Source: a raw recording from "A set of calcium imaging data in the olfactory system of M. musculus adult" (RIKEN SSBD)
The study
In vivo two-photon GCaMP imaging of the adult mouse olfactory system (sensory neuron cell bodies, their axon terminals in glomeruli, and mitral/tufted cells), comparing activity during nasal airflow and during odors at several dilutions.

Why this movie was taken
It is one full-field recording from the odor series. A living, tracheotomized mouse expresses GCaMP3 (brighter when calcium rises) in olfactory bulb mitral/tufted cells; the imaged structures are inferred to be their dendrites in glomeruli. Odor: nonanone 1:100 (dilution from the file name). Artificial sniffing is inferred, one cycle per 0.6 s. Odor onset, inferred from other sampled trials, is about 55 s; offset is not given. Both panels show the same 509 x 509 µm field. Left: fluorescence (gray). Right: dF/F against the 48-53 s mean: black no change, red +30%, yellow +80%, white +150% or more, blue -25%, cyan -50%. There are 88 frames, 0.429 s apart, from 39.9 to 77.3 s of an 81 s recording, with a 3-frame running mean, spatial smoothing and no motion or bleaching correction. Single sniffs are not resolved; flicker or banding may be aliasing.

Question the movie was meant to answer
Does mitral/tufted cell calcium change around the time of odor delivery, and if so where, when and in which direction?

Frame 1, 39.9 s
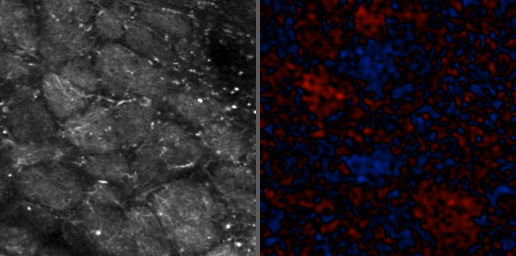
The mitral and tufted cells, the output neurons of the olfactory bulb, are idling before odor, with modest calcium differences from one glomerulus to the next. Their GCaMP3-filled apical dendrites probably make up the rounded, finely textured compartments packed across this field, with darker borders where periglomerular cell bodies would sit unlabelled; the thin bright processes between them are probably dendrites. In the mouse, sensory axons carrying one receptor type converge on each glomerulus and release glutamate onto these tufts, while periglomerular, short-axon and granule cells inhibit the output neurons. Calcium can therefore rise with excitation or fall when ongoing firing is suppressed. Nonanone, a ketone, will test which glomeruli do which.

Some 15 s before the expected onset, activity is already uneven: the bright glomerulus just above left-centre and a large one at lower right sit under 10% above their 48-53 s level, while two others, one upper-central and one just below left-centre, sit slightly below. Because these patches match whole glomeruli, each tuft population probably fluctuates together, through spontaneous firing or airflow, which drives sensory neurons even without odor [PMC13116878]. Sniff cycles sampled too slowly could produce similar opposing patches, and the fine mottling elsewhere is at noise level.

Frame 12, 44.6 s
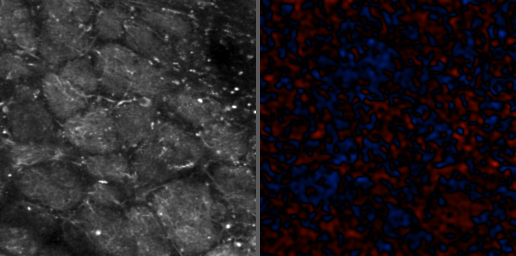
The output neurons are still in their pre-odor state, and their glomerular calcium wavers around the reference level without building into a response. The raised bright glomerulus above left-centre fades most of the way to reference within about 2 s, and the nearby dip in the one just below left-centre also disappears. The large lower-left glomerulus sits slightly high at 40.8 s, low around 42.5 s, and near reference by 43.8 s; a small lower-central one swings with it but more strongly, from +6% to about -8% at 42.5 s and back. Only the large lower-right glomerulus tends to stay modestly high, with interruptions.

Such reversals suggest brief shared activity, not lasting excitation or inhibition. In other work, gap junctions can synchronize mitral cells of one glomerulus [PMC3459005] and glutamate spillover may help, which could make each fluctuate as a unit here. Airflow-driven input is another possible source, but the lower-left changes sometimes spread sideways across neighbours, so undersampled sniffing remains plausible. A convincing odor response must outlast or exceed these swings.

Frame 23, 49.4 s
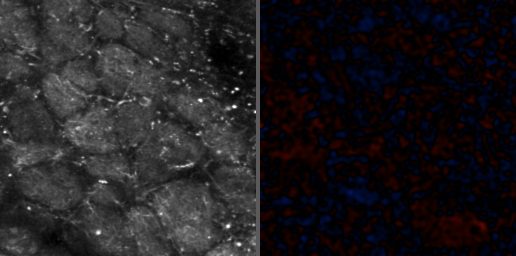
One small lower-central glomerulus loses calcium for about 3 s while the rest of the output network keeps fluctuating before odor. Its mitral and tufted dendrites fall below reference between 45.5 and 46.3 s, stay about 11% low through 47.2 s, then recover gradually and are nearly back by 49.4 s. That is the largest excursion so far and the second dip of this glomerulus, so its drive seems unusually unsteady. Other glomeruli change independently: the one beside the large lower-right glomerulus rises briefly at 45.5 s, and an upper-left one at 47.6 s, each by about 5%.

A fast fall with slow recovery could be a pause in the tufts' ongoing firing, perhaps from a lull in sensory input or from periglomerular or short-axon inhibition; the movie cannot separate these. Tissue movement, suggested by paired edges along dendrites at 46.3–46.8 s, is too small and brief to account for the dip. The calmer map at 49.4 s lies inside the reference window, so it does not show that the cells have quieted.

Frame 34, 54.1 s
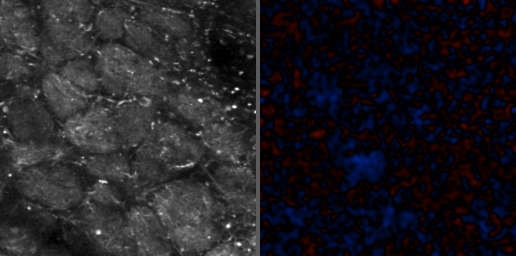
The output neurons remain in shifting pre-odor activity. The small lower-central glomerulus that lost calcium earlier now overshoots: its mitral and tufted dendrites pass from slightly low at 49.4 s through reference to a modest rise from 51.1 s, strongest at 52.4 s (about +7%) and largely gone by 53.7 s. This reversal suggests a slow swing in excitability or input, perhaps rebound firing after suppression, rather than lasting inhibition.

The glomerulus just above it dips briefly at 51.5 s, returns to reference by 52.4 s, then falls as a whole unit to about -8% at 53.7–54.1 s. The two are only loosely opposed, so separate fluctuations or undersampled sniffing explain them as well as lateral inhibition through short-axon cells. An upper glomerulus rises briefly at 51.9–52.4 s, and the large lower-right one slips from slightly high at 49.4 s to about reference at 51.1 s, so its earlier elevation was not sustained.

The 54.1 s dip precedes the inferred odor onset, so it is not yet evidence of a nonanone response.

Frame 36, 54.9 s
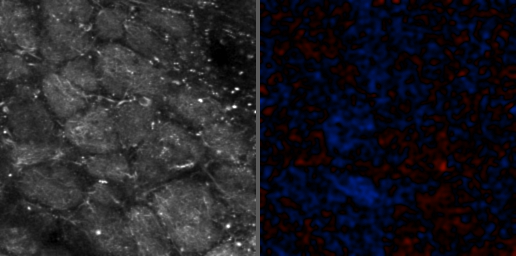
The output neurons are still trading small calcium dips between neighbouring glomeruli, with no clear nonanone response. The glomerulus that was low at 54.1 s weakens to a partial, patchy dip by 54.5 s and is near reference by 54.9 s. Meanwhile, the small lower-central glomerulus just below it, which overshot at 52.4 s, falls below reference again, and the left-centre glomerulus also dips across most of its width. Recovery in under a second suggests the first dip was a brief lull in tuft firing or sensory drive, not the start of sustained inhibition.

The large lower-right glomerulus and the one above it are faintly raised, within their earlier range. Low and high zones partly form horizontal bands at 54.9 s, so undersampled sniffing may contribute. Because the running mean reaches about 55.3 s, early odor could be mixed in; the new dips would have to deepen or persist to count as suppression by nonanone.

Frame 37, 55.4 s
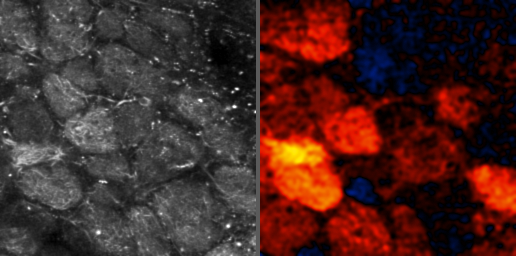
Nonanone has probably reached the nose: mitral and tufted dendrites in many glomeruli now gain calcium together, the first change clearly beyond the baseline swings. The flattened left glomerulus reaches about +80% and visibly brightens in raw fluorescence, and the large lower-left one beneath it is not far behind. Upper-left, left-centre, bottom-centre and right-edge glomeruli rise less. The sharp glomerular borders argue against movement or a sniffing band. Receptor-matched sensory axons probably release glutamate onto each tuft, with calcium entering through NMDA receptors and voltage-gated channels during firing. Graded rises would fit differing receptor sensitivity. The running mean mixes in neighbouring frames, so this early rise is blurred in time.

The left-centre glomerulus reverses its 54.9 s dip, so that was not suppression by odor. The small lower-central one stays low beside its strongly excited neighbour, and an upper-central one dips weakly. Lateral inhibition is possible, but the former was already low and both dips remain within the baseline range.

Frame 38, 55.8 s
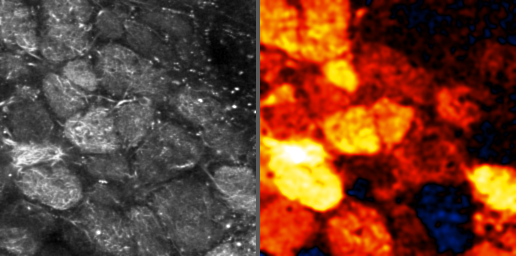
Nonanone excitation is deepening and spreading: glomeruli that led at 55.4 s climb further, while others are only now recruited. Mitral and tufted dendrites in the flattened left glomerulus approach or exceed +150%; the large lower-left, right-edge, upper-left and left-centre ones also strengthen. A small glomerulus beneath the upper-left pair jumps from near reference to about +75–80%, and the right neighbour of the left-centre one goes from about +5% to +50%, both brightening in raw fluorescence. Their lag is real but no longer than about one scan (0.4 s); it could reflect less sensitive receptors needing more odor or another sniff, or slower recruitment through external tufted cells.

The upper-central glomerulus reverses to a mild rise and the small lower-central one returns toward reference, so neither dip was sustained suppression. The large lower-right glomerulus now falls as a unit, by about 5%. Reduced sensory input or lateral inhibition from excited neighbours is possible, but this matches baseline swings and must persist to count.

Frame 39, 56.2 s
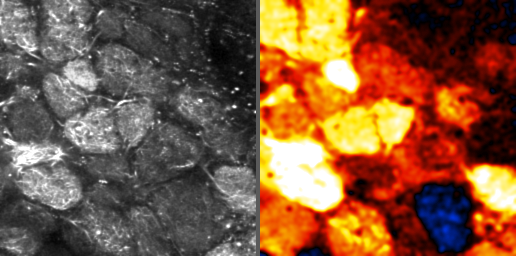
Nonanone is now driving strong excitation in some glomeruli while one neighbour moves further the opposite way. The late-recruited small glomerulus beneath the upper-left pair climbs in one frame from about +80% to the display ceiling of +150%, and the right neighbour of the left-centre glomerulus overtakes it. Late recruitment therefore did not mean a weak response; perhaps local excitation through external tufted cells builds steeply once sensory input crosses threshold. The flattened left and large lower-left glomeruli are at the ceiling too, so their further growth cannot be judged there. A thin process below the right neighbour also gains calcium, probably a dendritic trunk sharing the tuft's activity.

The large lower-right glomerulus deepens to about −10% across its whole outline and darkens in raw fluorescence, beyond its own baseline swings. The same glomerulus dips equally at this moment in two other nonanone trials, so this is probably odor suppression. Periglomerular or short-axon inhibition could cut tonic firing, but in other mice suppressed output tufts nearly always receive less glutamate too [PMC8059884], so reduced sensory drive is at least as likely. The small lower-central glomerulus is only slightly above reference.

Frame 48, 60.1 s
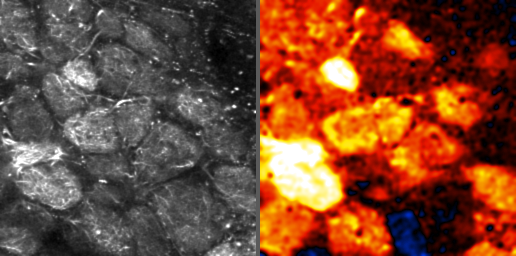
The output neurons' nonanone response is splitting into glomerulus-specific time courses. Tufts in the upper-left pair peak near 56.7 s and fall to about +40% by 60.1 s. The right neighbour of the left-centre glomerulus reaches the display ceiling at 56.7–57.5 s, then also declines, while the flattened left and large lower-left glomeruli stay at or near it. Meanwhile a slender upper glomerulus climbs slowly from near reference to about +65%, more at its core. Because rises and falls coincide, odor ending or bleaching alone cannot explain the declines; receptor adaptation and periglomerular feedback inhibition are likelier. In other mice, glutamate input to weakly responsive glomeruli can likewise build over repeated sniffs [PMC8059884].

The large lower-right glomerulus recovers from 57.5 s and is back near reference by 58.0 s, so its suppression lasted under 2 s and marks odor onset rather than sustained inhibition. Its narrow left neighbour, raised about 10% until 56.2 s, instead drops from about 56.7 s and is roughly 10% down at 60.1 s, already as long as the longest baseline dip. This brief excitation followed by suppression makes it the better candidate for sustained odor-evoked loss of drive, through reduced sensory input or lateral inhibition.

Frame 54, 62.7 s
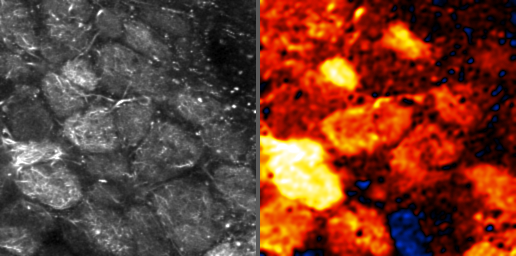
Nonanone excitation is now relaxing in most recruited glomeruli, gradually and at different rates. Mitral and tufted tufts in the glomerulus just above the flattened left one fall from about +45% to +20%, mostly by 61.4 s. The small glomerulus beneath the upper-left pair leaves the display ceiling for roughly +100–110%, the large lower-left one also slips below it, and right-side glomeruli lose much of their rise. The flattened left one stays nearest the ceiling, and the slender upper late responder holds near its plateau.

With nearly all responders now declining, waning odor becomes plausible alongside receptor adaptation, which earlier work found to be mainly peripheral during prolonged odor [PMC4585128], and feedback inhibition. Bleaching fits poorly, since the large lower-right glomerulus stays near reference. Calcium is falling over seconds, slower than GCaMP3 usually decays after brief firing, so some drive probably persists.

The narrow glomerulus beside it remains about 10% down, now more than 5 s and longer than any baseline dip, strengthening the case for sustained odor-linked suppression, whether from reduced sensory input or lateral inhibition.

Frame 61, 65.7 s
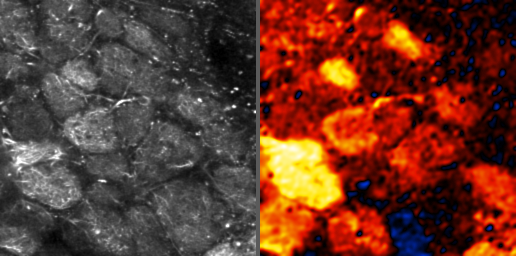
The output neurons keep losing calcium smoothly, with no fresh recruitment, so the drive evoked by nonanone is probably fading rather than switching off. The flattened left and large lower-left glomeruli, the most persistent responders, now slip below the display ceiling across most of their area. The small glomerulus beneath the upper-left pair eases to roughly +90%, and the slender upper late responder declines only slightly. The right neighbour of the left-centre glomerulus, which once overtook it, falls to about +25%, while left-centre stays higher, especially around its rim. Peak strength therefore does not predict persistence. Receptor adaptation, odor clearance or local inhibition could set each glomerulus's decay; the brighter rim may mark tuft subregions with more remaining input.

The narrow lower glomerulus stays suppressed, now more than 8 s, though its dip becomes slightly patchier from 64.8 s. That could be early release from inhibition or returning sensory input, but the change is small. Scattered below-reference specks near the right edge are noise-level, and slight bleaching could contribute there.

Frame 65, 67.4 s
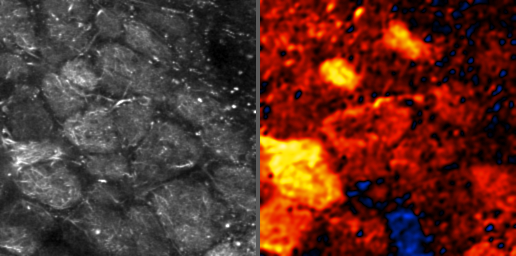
Nonanone drive now seems to drop abruptly in many glomeruli. Calcium barely changes through 67.0 s, then falls together at 67.4 s. Left-centre tufts lose their bright rim and dim in raw fluorescence, while the triangular glomerulus right of centre and the bottom-centre and right-edge ones also sink toward reference. The flattened left and large lower-left glomeruli step down but stay strongly raised. Such synchrony fits odor ending, or one weaker sniff, better than separate adaptation in each glomerulus, so the earlier reading of fading rather than switching off may need revising if the fall continues.

Responses are not uniform: left-centre's right neighbour rises slightly and the large lower-right glomerulus edges up to reference, perhaps through relief from inhibition, which argues against bleaching or a simple focus shift. The small glomerulus beneath the upper-left pair falls little, probably reflecting lingering input or residual calcium.

The narrow lower glomerulus is again uniformly low after more than 10 s, so its earlier patchiness was not release from suppression.

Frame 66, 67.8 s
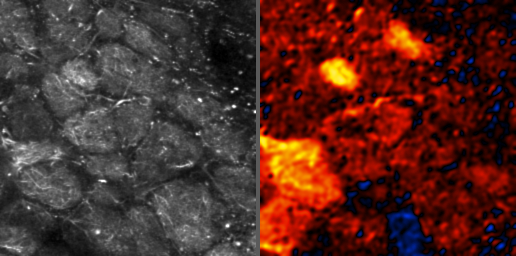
Mitral and tufted tufts keep losing calcium for a second frame, so nonanone drive is probably ending rather than wavering, although the running mean would also spread one abrupt drop across these frames. The right-edge glomerulus loses close to half of its remaining rise and its sharp outline. Left-centre sinks toward reference, and the flattened left and large lower-left tufts step down again to roughly +40–60%. A shared fall across separate glomeruli points to withdrawal of common sensory input, though a weaker sniff remains possible.

Decay still differs: the small glomerulus beneath the upper-left pair holds near +75–80%, and the slender upper one slips only a little, perhaps because local excitation or slow calcium clearance outlasts the input. The large lower-right glomerulus moves the other way, to about +10%, again arguing against bleaching and suggesting release from something that opposed it during odor.

The narrow lower glomerulus remains about 10% down. If odor has ended, its inhibition or lost drive has not yet reversed; its recovery would test that link.

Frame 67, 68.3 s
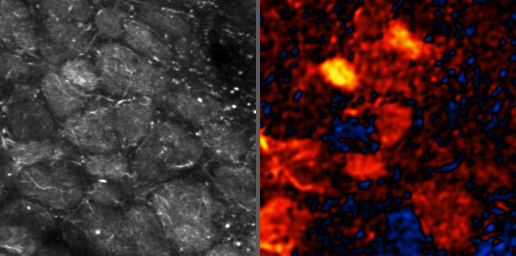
Nonanone's common drive has now largely collapsed, and some glomeruli answer its loss with a rise. Mitral and tufted tufts in the flattened left and large lower-left glomeruli, the longest-lasting strong responders, fall to roughly +20% and +10% and dim in raw fluorescence. What remains in the latter follows a thick dendrite, perhaps because calcium clears more slowly there, though a small shift of this bright process could contribute. Three similar steps in a row are what the running mean makes of one abrupt, lasting drop, which favours odor withdrawal over one weak sniff. Two other nonanone trials collapse at the same time, about 12 s after onset, so the fall is locked to the stimulus.

As left-centre dips below its reference, the small glomerulus below it climbs to about +28% and the large lower-right one to about +15%, well beyond their baseline swings; left-centre's right neighbour merely holds near +20%. Both rises recur in the other trials, so they are off-responses. Release from lateral inhibition or rebound excitation of external tufted cells after inhibition [PMC7304284] could produce them, as could altered sensory firing.

The small glomerulus beneath the upper-left pair still holds near +70%, so some drive or slow calcium persists there. The narrow lower glomerulus remains suppressed, so its recovery still lags.

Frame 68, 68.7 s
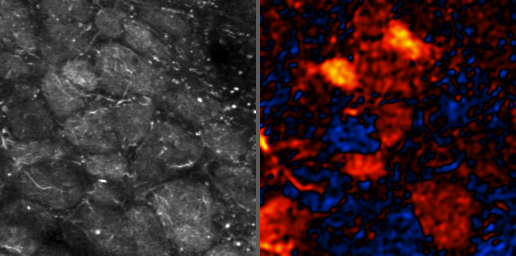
The output neurons that nonanone drove hardest are now crossing from excitation to a mild undershoot. Tufts of the large lower-left glomerulus, among the strongest responders, fall below reference on both sides of the thick dendrite, which stays near +30%. Left-centre's undershoot fills more of its outline at about −7%, deeper than its baseline dips, and the flattened left glomerulus retains only streaks of raised signal. Lingering inhibition, afterhyperpolarization or adapted sensory axons could push activity below its earlier level once odor drive goes. A slight shift of the bright dendrite could add to its contrast.

Bleaching alone fits poorly, because the large lower-right glomerulus stays raised as a unit and the small one below left-centre holds near +30%. The small glomerulus beneath the upper-left pair finally declines, to about +55%, whereas the slender upper one does not, so their persistence may differ in origin.

The narrow lower glomerulus stays about 8% low without clear recovery; it stands out less only because its neighbours have lost their odor-driven rise.

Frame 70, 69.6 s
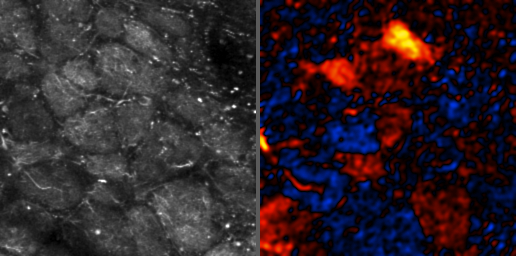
The odor-driven output neurons now split further: most settle at or below their earlier level while one glomerulus strengthens. The slender upper late responder, which had sagged to about half of its peak by 68.3 s, climbs back to about +65%, near +90% at its core, just as the small one beneath the upper-left pair falls to roughly +30–40%, mostly by 69.1 s. Slow calcium clearance cannot explain a renewed rise, so the slender glomerulus probably still receives input or sustains itself through local excitation. In the other, drive appears to have stopped.

The mild undershoot persists in left-centre tufts, spreads through more of the large lower-left glomerulus around its thick dendrite, and appears patchily farther up the left side. Lingering inhibition or adapted sensory axons remain plausible, with slight bleaching a possible contributor. The large lower-right glomerulus is still raised but fading, to about +9%; the small one below left-centre weakens.

The narrow lower glomerulus stays about 8% low, and its bottom-centre neighbours are now mildly low too, so its dip is less distinctive.

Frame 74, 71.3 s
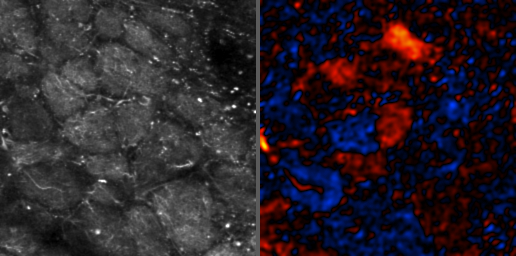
The last odor-driven excitation is now ebbing. The slender upper glomerulus, which strengthened at 69.6 s, loses calcium smoothly from about +65% to +40%, and the small one beneath the upper-left pair slips to roughly +20%. The slender glomerulus's rise was therefore a brief late peak; whatever drive sustained it, whether residual sensory input or local excitation, is probably running down too.

Left-centre tufts and the large lower-left ones remain mildly below reference, now for about 2–3 s, so their undershoot is more than a momentary dip. Left-centre's right neighbour instead regains a little calcium, to about +15%, filling its outline up to their shared border. Such opposite states in adjacent glomeruli argue against bleaching or a focus shift alone and fit separate local control, perhaps lingering inhibition in one and residual excitation in the other; both lie beyond their baseline swings.

The large lower-right glomerulus drifts down toward reference, so its off-response is fading over about 3 s. Its narrow left neighbour stays low, with no recovery yet.

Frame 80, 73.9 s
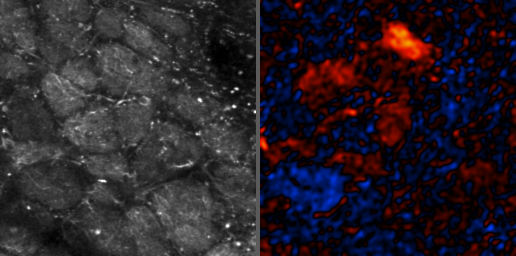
The output neurons are recovering after odor on separate schedules, with one suppression easing while another deepens. The narrow lower glomerulus regains part of its calcium at about 72–72.6 s, 4–5 s after the common excitation began collapsing, and then hovers patchily just below reference. That is its first sign of release, consistent with sensory drive returning or odor-linked inhibition wearing off, but it is incomplete and no larger than a baseline swing. The small lower-central glomerulus meanwhile dips to about −9% at 73.0–73.4 s and starts back, repeating its pre-odor habit.

The large lower-left glomerulus goes lower, to about −10%, with the dip filling its outline as the signal along its thick dendrite fades. This dendritic fade fits slow calcium clearance, though a slight focus shift could mimic it. Adapted sensory axons or lingering inhibition could hold its tufts down; left-centre's recovery toward reference argues against bleaching alone.

The slender upper glomerulus stops declining and holds near +35–40%, so some drive probably persists. The bright glomerulus between left-centre and the small one beneath the upper-left pair rises slightly, by under 10%, within baseline range.

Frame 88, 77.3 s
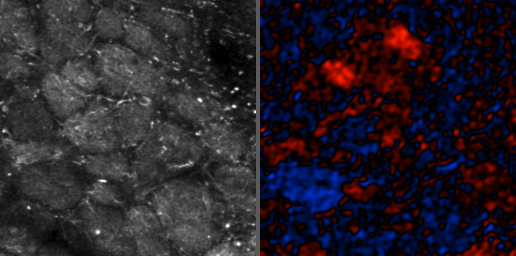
The output neurons end the movie mostly back near their pre-odor state, with a few glomeruli still settling. Tufts of the slender upper late responder lose calcium gradually, from about +40% to +20%, so its residual drive is still running down over 20 s after odor onset. The small glomerulus beneath the upper-left pair instead recovers slightly, to just over +20%, as its bright neighbour sinks toward reference; this could be renewed local excitation or an ordinary swing. Left-centre's right neighbour also fades.

The small lower-central glomerulus makes the largest new change: from about −9% at 73.4 s it rises as a unit to about +15% at 75.6–76.4 s, then declines. It swung both ways before odor, so this is probably its own unsteady drive rather than a late odor response.

The large lower-left glomerulus, once among the strongest responders, stays about 10% down, consistent with adapted sensory axons or lingering inhibition. Its thick dendrite reappears at 75.2–75.6 s and fades again by 76.9 s while the surrounding tufts stay low. A slight focus shift explains this better than firing, which weakens my earlier reading of slow dendritic calcium clearance. The narrow lower glomerulus wavers between about −6% and reference, so its release from suppression is only partial.

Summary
Mitral and tufted cells carry odor information out of the olfactory bulb. Their apical tufts receive glutamate from receptor-matched sensory axons within each glomerulus, while local interneurons restrain them. Before odor (39.9–54.9 s), tuft calcium wavered by up to about 10% up and down, often glomerulus by glomerulus. From 55.4 s, close to the inferred nonanone onset, many glomeruli rose together. The flattened left and large lower-left ones reached the display ceiling by 56.2 s, and smaller glomeruli joined at 55.8–60 s. The large lower-right glomerulus dipped about 10% at 55.8–57.5 s, and its narrow left neighbour, after a brief rise, stayed about 10% low from about 57 s until it partly recovered near 72 s. Excitation relaxed gradually to 67 s, at different rates, then collapsed in most responders at 67.4–68.7 s, probably as odor ended. The lower-right glomerulus and the small one below left-centre then rose briefly, the slender upper glomerulus outlasted the collapse, and left-centre and large lower-left tufts undershot. By 77.3 s most were near baseline. Receptor tuning, adaptation and inhibition probably shaped these differences but were not measured.

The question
Yes, calcium changes around odor delivery, predominantly upward. The movie answers this clearly for excitation: the rise at 55.4 s far exceeds the baseline swings, follows glomerular borders and brightens the raw fluorescence. It is strongest in the flattened left and large lower-left glomeruli at 56.2–62.7 s, with weaker or later rises elsewhere. Two other nonanone trials of the same field share the onset, the collapse about 12 s later, and the main pattern, so these are locked to the stimulus. Decreases are small, about 10%. The lower-right dip at onset is brief but recurs in every trial; the narrow glomerulus's dip is convincing by its duration, and its start recurs too, but its recovery varies. Stimulus times are inferred and there is no air-only control, so attributing the changes to nonanone rather than its delivery rests on timing. Sniff-by-sniff timing is unresolved.

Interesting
1. The slender upper glomerulus responded late, peaked again near 69.6 s and kept about +20% (30% at its core) at 77.3 s. Local excitation or lingering sensory input could sustain it. I am confident in its slow rise and persistence, which recur across trials, less in the second peak and not in the cause. Imaging its sensory terminals alongside its tufts, with concentration steps, would separate these.

2. The lower-right glomerulus dipped at odor onset and rose about 15% at odor end, while large lower-left tufts went from strong excitation to about −10%. Both recur across trials. Lateral inhibition with rebound could explain the first, and adapted axons, lingering inhibition or afterhyperpolarization the second; focus shift may contribute to the second, given the dendrite fading and reappearing. Motion-corrected longer recordings, with GABA receptors blocked, would test it.

3. Two adjacent lower glomeruli dipped for different times, under 2 s versus about 15 s. In other mice, suppressed output tufts usually show reduced glutamate input [PMC8059884], so loss of sensory drive rivals lateral inhibition. I am fairly sure of both dips, not of their cause. Glutamate imaging in these glomeruli, air-only controls and silencing short-axon cells would help.

